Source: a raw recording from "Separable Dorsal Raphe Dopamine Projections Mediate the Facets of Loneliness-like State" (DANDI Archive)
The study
The authors image central amygdala neurons in freely moving DAT-Cre mice and ask how dorsal raphe dopamine input and social isolation affect the way these neurons represent social and non-social stimuli. Dopamine neurons express red-light-gated ChrimsonR or, as a control, tdTomato.

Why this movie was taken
It is one of many sessions (group-housed with or without red light, or after 24 h isolation), not chosen for its content. Male C407 (dominant rank, ChrimsonR) was group-housed, red light off. A one-photon head-mounted microscope views GCaMP7f neurons (brighter when active) through a GRIN lens. Left: spatially filtered fluorescence. Right: the same field minus each pixel's 25th percentile in this clip, so increases are bright. The outer ring is the lens rim, which can flicker with motion; dark halos round active cells come from the filter. The clip (0 to 59.7 s, 200 frames about 0.3 s apart, each averaging 6 raw frames) starts 7.8 min into a 16 min recording, by protocol with a juvenile mouse and an object present; approach times are not given. The authors motion-corrected the movie; bleaching is uncorrected. Scale unknown; the view may be rotated or mirrored.

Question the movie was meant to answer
Which amygdala cells, if any, change fluorescence during this minute, when and where, and which changes could be motion?

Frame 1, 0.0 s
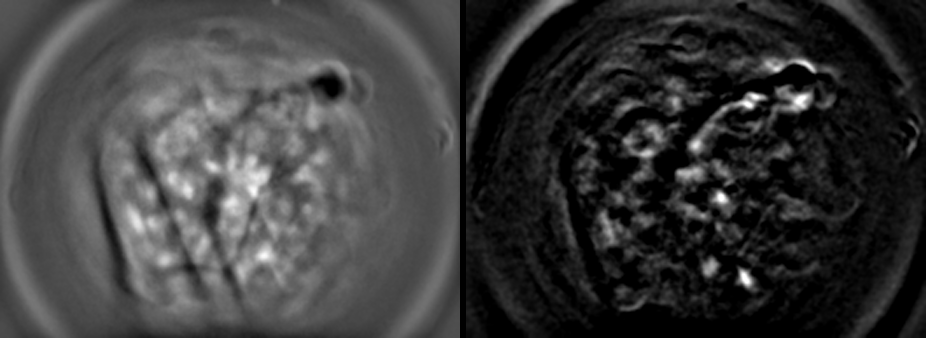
The central amygdala is a mostly GABAergic nucleus that helps set how an animal responds to salient events, including other animals. When its neurons spike, calcium enters through voltage-gated channels and GCaMP7f brightens, then dims over roughly a second or less as calcium is cleared, so brief bursts should appear as flashes confined to single somata. Dorsal raphe dopamine axons project here and can tune these cells through dopamine receptors. With the red light off and the mouse group-housed, ChrimsonR is not being deliberately driven, so this session samples activity under whatever dopamine the animal releases itself, with a juvenile and an object available.

At this moment a few neurons are probably in a raised-calcium state: compact, soma-like spots stand above their own baseline near the centre of the field and in a pair toward one edge of the tissue. Many other cells glow steadily in the filtered view, which reflects indicator level and resting calcium as much as firing. Blood vessels cross the tissue as dark lines. The long curved streak beside one vessel, and the bright edges at the dark spot and lens rim, more likely reflect tissue displacement than spiking. One frame cannot separate the two; a neuron should rise and decay in place.

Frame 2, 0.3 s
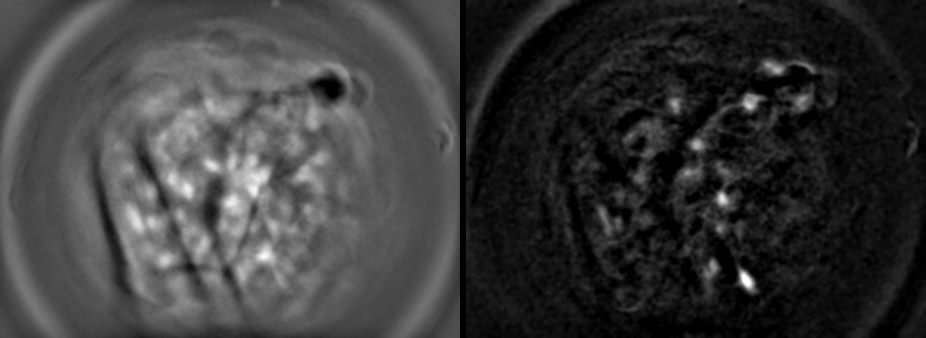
The tissue has probably settled back towards its usual position under the lens, leaving a small set of neurons with raised calcium. The mottling across the field, the vessel edges and the lens rim all faded together within 0.3 s. Amygdala cells and a glass rim share no calcium signal, so a brief shift of the brain against the lens explains this better than a population-wide drop in firing.

The cell near the centre and the brighter of the lower pair stayed bright in place through the shift, which strengthens the case that they are active; its partner is weaker. GCaMP7f's decay means persistence over one frame could be either continued spiking or calcium still being cleared.

The earlier note treated the streak beside the vessel as displacement throughout, but only its shaft faded: a compact spot remains at each end, probably two neurons. Spots bordering the dark area remain doubtful, because a small offset there mimics brightening.

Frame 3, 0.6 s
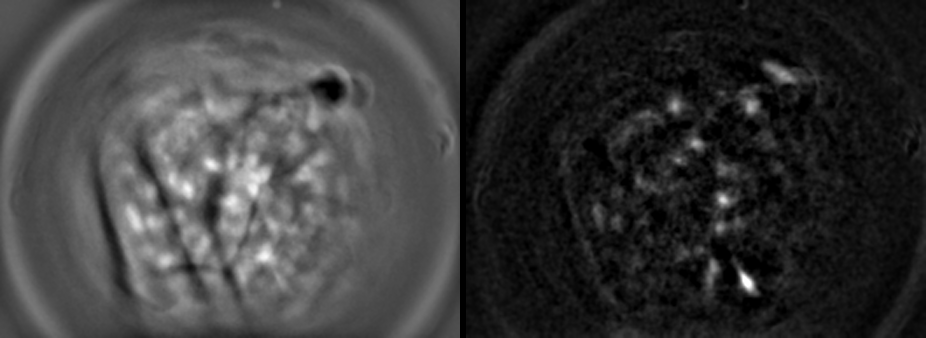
A handful of amygdala neurons still hold raised calcium as the tissue settles further. The streak's shaft beside the vessel has now vanished, but the compact spots at its two ends remain in place, as do the central cell, another soma-sized spot farther toward the rim, and the brighter of the lower pair. This strengthens the reading of the end spots as neurons and the shaft as a displaced vessel edge.

None of these spots shows a clear decay across 0.3 s. Continued spiking could be replenishing their calcium, though slow clearance, or a lasting offset from focus or bleaching, could look the same this early in the clip.

Beside the dark area, one spot has disappeared and another has stretched into a slanted band while the bright rim faded. A soma should not change shape this way, so residual motion is likelier there. The weaker lower cell has dimmed and narrowed, so its activity remains uncertain.

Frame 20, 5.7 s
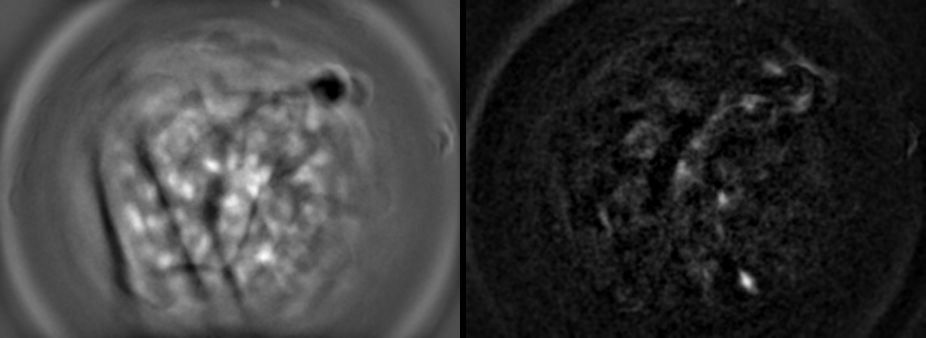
Several amygdala neurons stay above their clip baseline for the whole five seconds while slowly losing calcium: the brighter lower cell, the central one, and the compact spots at the two ends of the former streak. That outlasts GCaMP7f clearance after a single brief burst, so sustained firing before or during this interval is probable, although slow focus drift or bleaching could also make early fluorescence look raised.

The separate soma-sized spot toward the rim falls in place to about 40% of its early level by 5.7 s. The weaker lower partner and the small spot below the central cell also fade. This could be tapering firing, but not one fast decay, and a focus change could dim them together.

From 4.8 s a curved band returns along the vessel, and by 5.7 s it reaches the dark spot. A vessel shift or change in its calibre or filling explains this shape better than spiking. The upper-end spot keeps fading as the band brightens, as a neuron clearing calcium should. The lower-end spot dips near 3.3 s and recovers with the shift, but keeps the same position. Both therefore remain probable neurons overlaid by a displaced vessel edge. Just beyond the lower end, the band widens into a blurred patch that could be another cell or more displacement.

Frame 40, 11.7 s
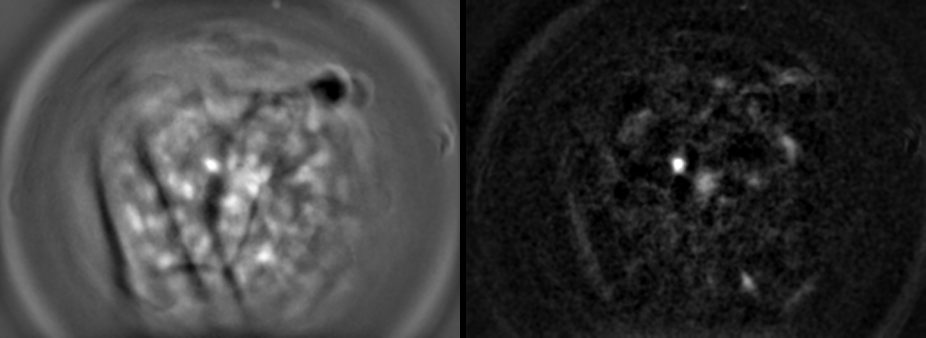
Activity among the amygdala neurons is shifting from one set of cells to others. A neuron just beyond the lower end of the vessel band is a distinct soma by 6.6 s and climbs to near its brightest at 11.7 s. It holds its place through tissue shifts near 6.6 and 10.8 s, when the dark spot's border and the mottling brighten together. A rise this long probably reflects repeated spiking that adds calcium faster than it is cleared. It lies about one and a half soma widths from the spot at the streak's lower end, so it is a different neuron; that earlier one decays to baseline by 11.7 s.

A second soma, beyond the central cell, appears by 8.7 s, peaks near 9.9 s and falls to about half by 11.7 s, as after a short burst. The central cell and the lower one dim. Opposite changes in neighbours argue against bleaching or uniform focus drift alone.

A broader patch beside the brightest neuron starts to rise near 9.6 s, before the 10.8 s shift, and outlasts it, so it is probably calcium in blurred, deeper cells. An elongated spot toward the rim also climbs from about 10 s and remains after the shift subsides, making calcium entry likelier there than displacement, although a curved vessel edge runs into it at 10.8 s.

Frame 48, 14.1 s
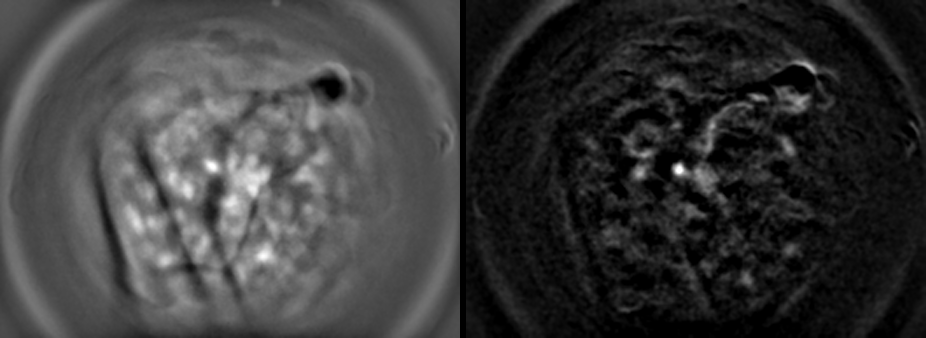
One amygdala neuron, the soma near the lower end of the vessel band, probably keeps firing while the tissue moves around it. It stays the brightest cell throughout, well past GCaMP7f decay from one burst, although its spot is smaller by 13.8 to 14.1 s. That shrinkage could be falling calcium or displacement, since the spot also shifts slightly at 14.1 s.

The broader patch beside it persists through shifts in different directions, so a real calcium rise, perhaps in blurred deeper cells, becomes more plausible. The elongated spot toward the rim likewise fades only gradually.

Tissue displacement explains most other changes. At 12.0 s one side of the vessel and dark spot brightens; from 13.2 s a band grows along the vessel's opposite side, and by 14.1 s the mottling sharpens across the whole field. This edge reversal suggests a shift in a different direction, not a wave of activity.

A new spot on the far side of the brightest neuron starts to rise just after 13.2 s and is a compact soma at 13.8 s, before the field-wide mottling. That order favours calcium entry in another neuron, with the shift exaggerating its brightness at 14.1 s. The lower cell persists to 13.8 s, then sinks into the mottling.

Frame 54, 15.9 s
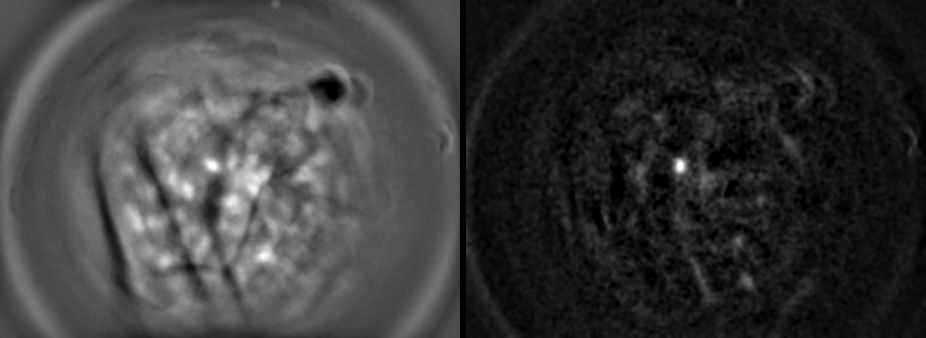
One amygdala neuron, the soma near the lower end of the vessel band, keeps its calcium high while the tissue shifts and then settles. Displacement peaks at 14.7 s, when the vessel band, dark-spot border, mottling and lens rim are all strongest, then collapses within about 0.6 s. The soma slides part of its own width with the tissue, returns, and regains a fuller, slightly elongated spot, so its earlier shrinkage was probably displacement rather than falling calcium. Several seconds of elevation still point to repeated spiking.

The spot on the soma's far side dims but does not vanish with the shift: at 15.6 to 15.9 s it still holds about half its peak, at the same site. It is probably a neuron whose calcium is being cleared. The broader patch outlasts the shift and wanes only slowly.

Two weak spots toward the lower rim stand out as the mottling clears. One is the earlier lower cell, which was masked rather than silenced at 14.1 s. The other was at baseline before the shift, rises between about 13.8 and 14.7 s and then declines in place. Because it remains after the tissue settles, a brief calcium transient in a second neuron is likelier than motion alone.

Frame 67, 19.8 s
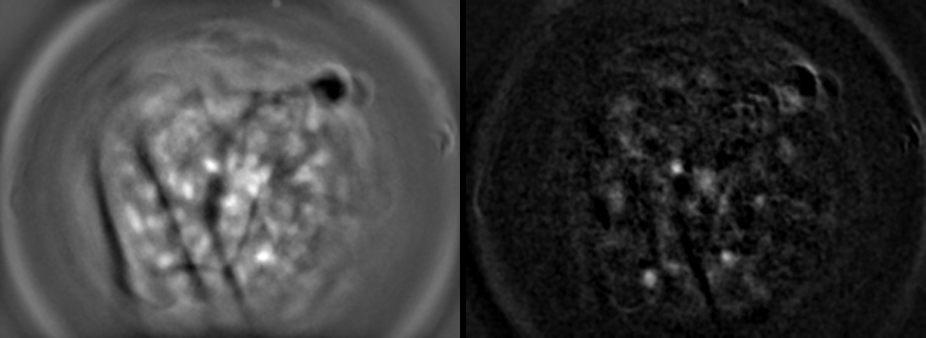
A second amygdala neuron probably fires a brief burst while the tissue is quiet. Farther toward the lens rim than the broad patch, it is barely visible at 15.9 s, bright by 16.5 s, peaks near 17.1 s and fades in place to somewhat under half by 19.8 s. This rise of under two seconds and slower fall is the clearest calcium transient so far. Halving takes more than two seconds, so firing may have tapered rather than stopped at once, or calcium may leave the indicator slowly in this cell.

The long-active soma dims gradually through 19.2 s, suggesting slower firing. At 19.8 s the vessel darkens, the dark-spot border and rim sharpen, and a dark hollow opens beside the soma, so its further shrinkage is probably displacement.

Near the lower rim, one neuron brightens from about 18.3 s to a peak near 19.5 s. A steadily bright cell deeper in the lower field climbs from about 18 s, roughly quadrupling its rise before 19.5 s. Both start and largely complete these changes before the shift, favouring real calcium entry.

The broad patch stays raised throughout, so its faintness at 15.9 s was not a lasting loss.

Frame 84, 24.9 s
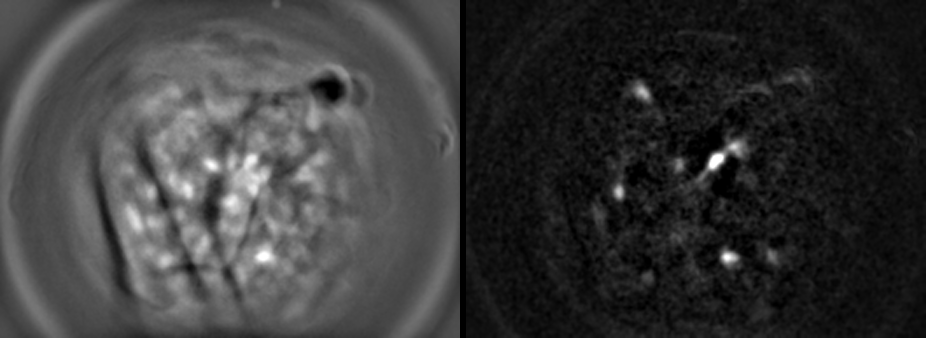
Several amygdala neurons raise calcium in overlapping but staggered fashion as the tissue settles, while earlier active cells taper. Vessel and dark-spot edges stay shifted to about 22.2 s, then weaken, yet a compact soma beyond the long-active cell starts near 20 s, is clear by 21.6 s and keeps brightening to 24.9 s. That mismatch favours repeated spiking. Its dark flanks deepen too, as the filter would produce, so they need not mean silenced neighbours. The patch at its far end may be a second neuron; the thin tail could be a neurite or a vessel edge.

The steadily bright lower cell keeps brightening to about 22.5 s and stays high after the shift, so its rise was not merely movement. Another soma toward the side rim strengthens over the same seconds. Late recruits are a soma near the opposite rim, faint at 24.0 s and strong by 24.9 s, and probably a weaker neighbour of the lower cell.

The long-active soma and the lower-rim neuron dim gradually, suggesting slowing firing. The broad patch looks forked and vessel-like only while the tissue is displaced. Its centre loses little signal and is then overlain by the new soma's tail, so its slow decline still fits blurred deeper cells.

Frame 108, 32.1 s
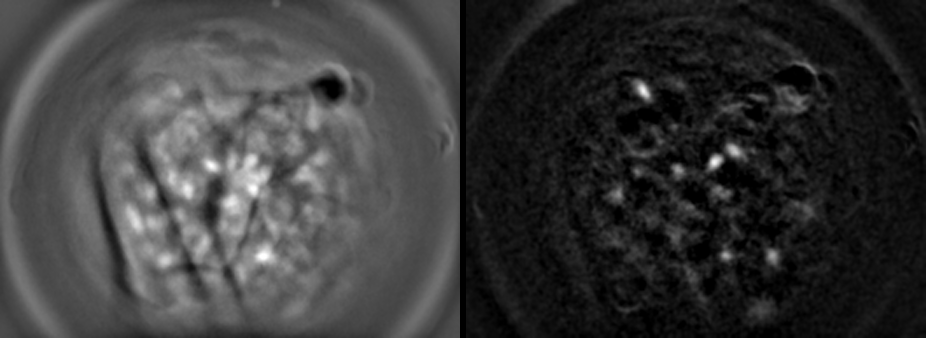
Activity passes through a small set of amygdala neurons with different timing, while the tissue shifts at 27.3 s and again at 32.1 s. The neighbour of the steadily bright lower cell is the clearest riser: faint at 24.9 s, it is strong by 26.1 s, peaks near 26.7 s and then decays over several seconds, while the lower cell itself declines. Opposite trends in adjacent cells argue for separate firing rather than a shared focus change.

The patch beyond the brightest soma strengthens into a compact spot by 28.5 s as that soma dims, so it is now probably a second neuron; the thin tail vanishes, leaving its identity unresolved. Below the pair, another soma rises from about 27 s to 29.4 s and stays raised. A diffuse glow near the lower rim may be an unfocused deeper cell.

The side-rim soma tapers. The opposite-rim soma falls to about a third of its peak by 30 s, then recovers fully by 31.5 s, before the shift, which makes renewed firing the best explanation. Two neurons seen earlier also flash again in place: the brief-burst cell of 17.1 s near 27 s, and the soma on the far side of the long-active cell near 29 s. The latter supports a neuron there at 14 s too.

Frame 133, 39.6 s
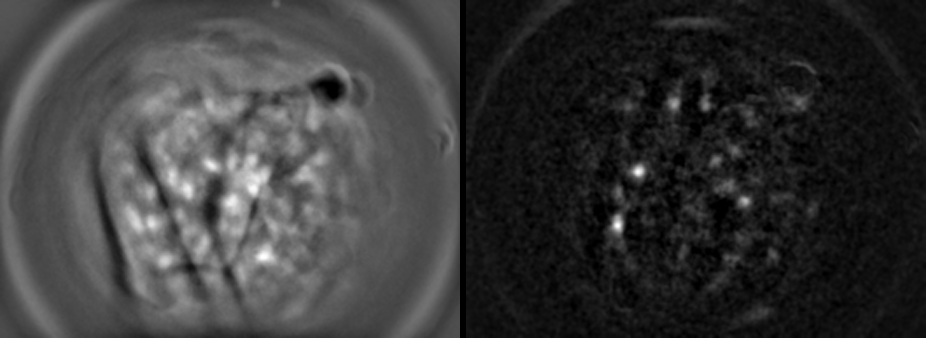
Amygdala activity comes in two waves in different cells. Around 33 s an elongated patch near the side rim, a cell farther toward the lower field and a soma near the patch rise within about a second of one another. They start during the 32.1 to 33 s shift but stay bright at 33.9 s with the tissue quiet, then fade over several seconds. A shared burst, perhaps from common input, is probable. The soma below the central pair brightens again beside them, but had been raised since 28 s. The lower-field cell lies at the site of the transient seen near 14.7 s.

The opposite-rim soma stays strong at 33.3 s and then decays smoothly, as does the central pair.

A separate neuron, near baseline at 36.0 s, is bright by 37.2 s and falls to about half by 39.6 s: a fast-rise, slower-fall transient. Displacement returns by 37.5 s and peaks again near 38.7 s. Through it, two somata on the far side of the tissue climb to become the brightest and stay so after it subsides, favouring new calcium entry. Two weaker spots nearer the opposite rim are visible by 39.0 s and brighter at 39.6 s as the field clears, so they are probably neurons too. One matches the rimward soma active at the start.

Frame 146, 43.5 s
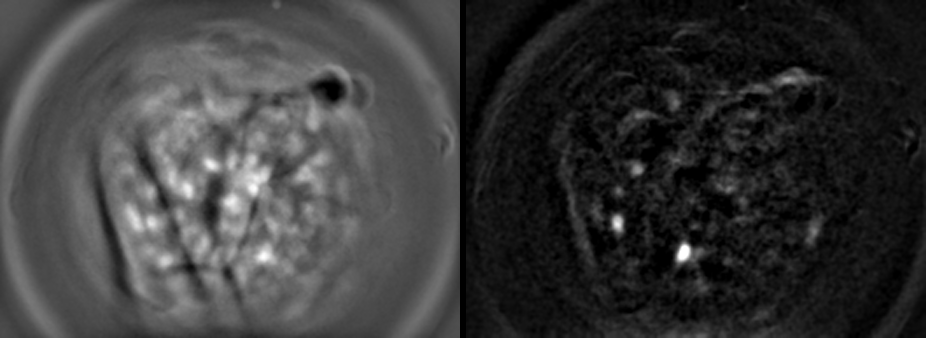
A new amygdala neuron, lying where the vessels converge in the lower field, is probably firing repeatedly. It is a narrow spot at 40.8 s, when vessel displacement alone could have produced it, but it stays in place as the tissue shifts back and forth. It is brighter still at 42.9 s, with the field nearly quiet, and brightest at 43.5 s. A climb of about four seconds suggests calcium entering faster than it is cleared; the renewed shift at 43.5 s may exaggerate only the last step.

The two far-side somata now diverge: one peaks near 40.2 s and falls to under half, while the other stays bright and dims only modestly, so their firing is at least partly separate. The transient neuron first seen at 37.2 s decays to a trace. Of the two weaker spots toward the opposite rim, one fades gradually through the shifts, as a neuron clearing calcium should, while the other halves within about two seconds. An elongated patch at the side rim, beside the one active near 33 s, rises from about 41.7 s and peaks at 42.9 s in the quiet field, favouring real calcium entry, though its shape leaves its identity uncertain.

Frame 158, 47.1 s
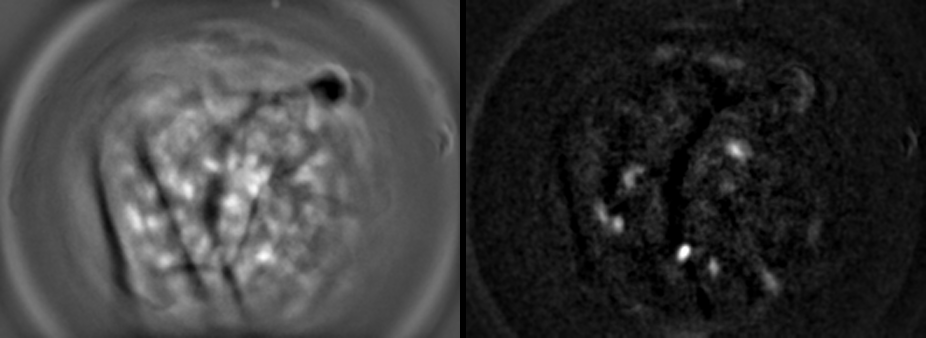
Amygdala activity spreads to several more neurons as the earlier tissue shift subsides. The soma where the vessels converge stays bright in place to 45.9 s, confirming that its rise was not just the shift at 43.5 s. It then loses about a quarter to a third of its signal by 47.1 s. Slower firing is possible, but the step coincides with darkening of the adjoining vessel, so displacement may contribute. A cell beside it, barely visible at 44.7 s, is bright by 45.3 s and declines over the next two seconds, as expected after a short burst. It lies at the site of the weaker lower partner seen at the start.

Across the central vessel, another soma climbs steadily from about 44.4 to 47.1 s while vessel and rim edges weaken, favouring repeated spiking over motion. It matches the partner of the brightest central soma of 24.9 s, so this is probably the same neuron rising again. The persistent far-side soma dims as an immediate neighbour brightens, so these cells are at least partly independent. A nearby soma broadens into an irregular patch, perhaps two overlapping cells.

At 47.1 s the central vessel darkens along its length without a matching bright edge, so a change in calibre or filling is possible, though displacement remains likely. An elongated patch toward the lower rim rises from about 46 s, but its identity is uncertain.

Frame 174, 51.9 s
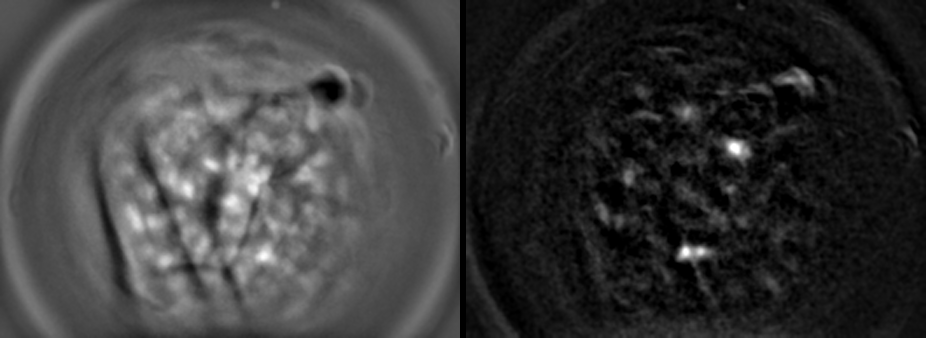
The soma across the central vessel is probably firing repeatedly. It brightens from 47.1 to 49.5 s, when the field is fairly quiet, then climbs a little further and holds in place through renewed displacement, with no clear decline by 51.9 s. That plateau outlasts GCaMP7f decay from one burst. The brightest lower-field soma also stays high but weakens slowly, suggesting slower firing.

A compact spot beside that lower soma is faint at 49.5 s and rivals it by 51.9 s. Its start before the shift favours calcium entry in a second neuron, but a vessel edge appears just below it at 50.4 s, so displacement may exaggerate the rise. The weaker cell nearby fades into that edge.

The opposite-rim soma, already active twice between 24 and 36 s, brightens a third time by 48.6 s and fades in place after 49.2 s. The brief-burst cell of 17.1 s also flashes again near 48 s. Neurons here are thus recruited repeatedly. The far-side cells and the elongated lower-rim patch dim. A diffuse spot near the upper central vessel brightens from about 50 s and keeps rising through a lull in the shift near 51.3 s, so a blurred neuron is more likely than motion alone.

The vessel darkening at 47.1 s had largely gone by 48.0 s, making displacement likelier than a calibre change.

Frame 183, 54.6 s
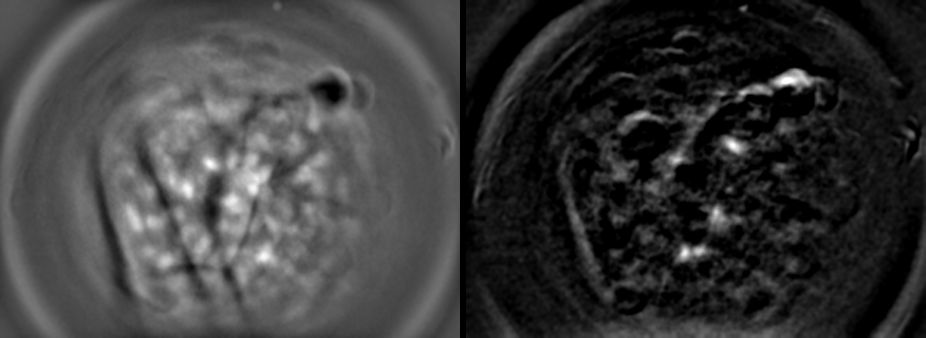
A new amygdala neuron, between the soma across the central vessel and the lower pair, probably begins firing. It is barely distinct at 52.2 s, appears as a soft soma-sized spot by 52.8 s and strengthens beyond 53.7 s. It remains at 54.0 s, when vessel and rim edges weaken markedly, so calcium entry is likelier than motion; its soft outline suggests it lies out of focus. Its sharper centre at 54.6 s coincides with a strong shift and need not mean more firing.

The soma across the vessel and both lower cells also stay bright through the quieter moment, strengthening the reading of the lower pair as two neurons. All three then weaken, perhaps as firing slows, though displacement may exaggerate the last step. The diffuse spot near the upper vessel also persists at 54.0 s while fading from its peak near 52.5 s, as a blurred neuron clearing calcium would. The lower-rim neuron of 19.5 s flashes again: it rises within about a second to 52.5 s, at the height of a shift, but outlasts it in place.

By 54.6 s the long vessel bands, dark-spot border and rim brighten together, which indicates tissue displacement rather than spreading activity.

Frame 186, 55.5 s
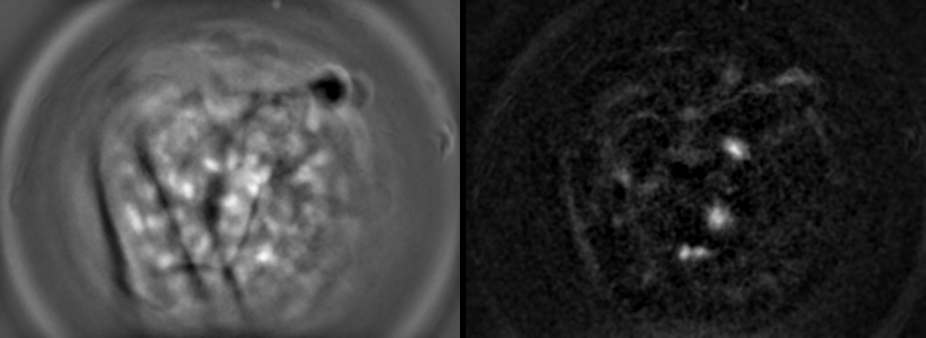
Four amygdala neurons probably keep their calcium raised while the displaced tissue returns towards its usual position. From 54.9 to 55.5 s the long vessel bands, dark-spot border, lens rim and mottling collapse together, fastest between 54.9 and 55.2 s, as a mechanical shift would. The soma across the central vessel, the newer soft soma and the lower pair stay bright in place. The first two show no clear decay, which suggests continued firing, though slow calcium clearance could contribute. The lower pair dims by about a fifth, which may be slowing firing, since it does not recover as the tissue settles.

The newer soma loses its sharp, off-centre peak and becomes a rounder, fuller spot. This supports displacement as the cause of that peak and fits a slightly out-of-focus neuron that is still active.

A tiny spot above the newer soma fades with the shift, favouring motion. A faint spot on the opposite side of the central vessel emerges as the tissue settles, too weak to call activity yet. Beyond the curved vessel band another soft spot, absent at 54.6 s, grows while the edges fade. That opposite timing favours calcium entry in a blurred neuron, although a change of focus is possible.

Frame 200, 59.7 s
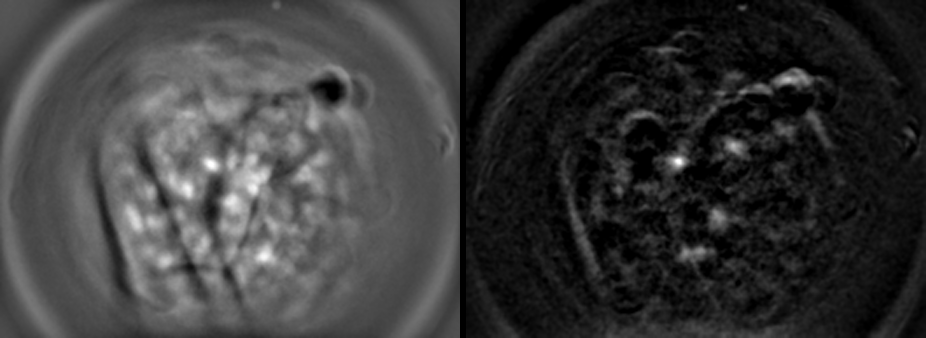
Activity passes from four tapering amygdala neurons to one that is probably starting to fire again. The soma across the central vessel, the softer soma and the lower pair are still bright at 56.1 s, when the tissue is quiet, then dim in place by roughly a quarter or less to 59.7 s. This slow fade suggests firing that slows rather than stops at once, although the shift from 57.0 s may add to it. The soft spot beyond the vessel band peaks near 56.4 s and fades more quickly.

At the lower end of the curved vessel band, a spot appears with that shift, so motion alone could have produced it at first; it overlies a steadily bright cell, where small offsets make large differences. However, it persists as edges weaken at 58.2 s, then becomes rounder and brighter by 59.7 s while the adjoining band fades. A similar displacement near 52 to 53.5 s brightened this site only weakly. These mismatches favour calcium entry, probably into the long-active soma of the first half-minute, whose position it matches within a fraction of a soma width; motion may exaggerate its size.

A weak spot toward the dark area, clearest from 58.2 s, remains doubtful. Without approach times, none of this can be tied to the juvenile or object.

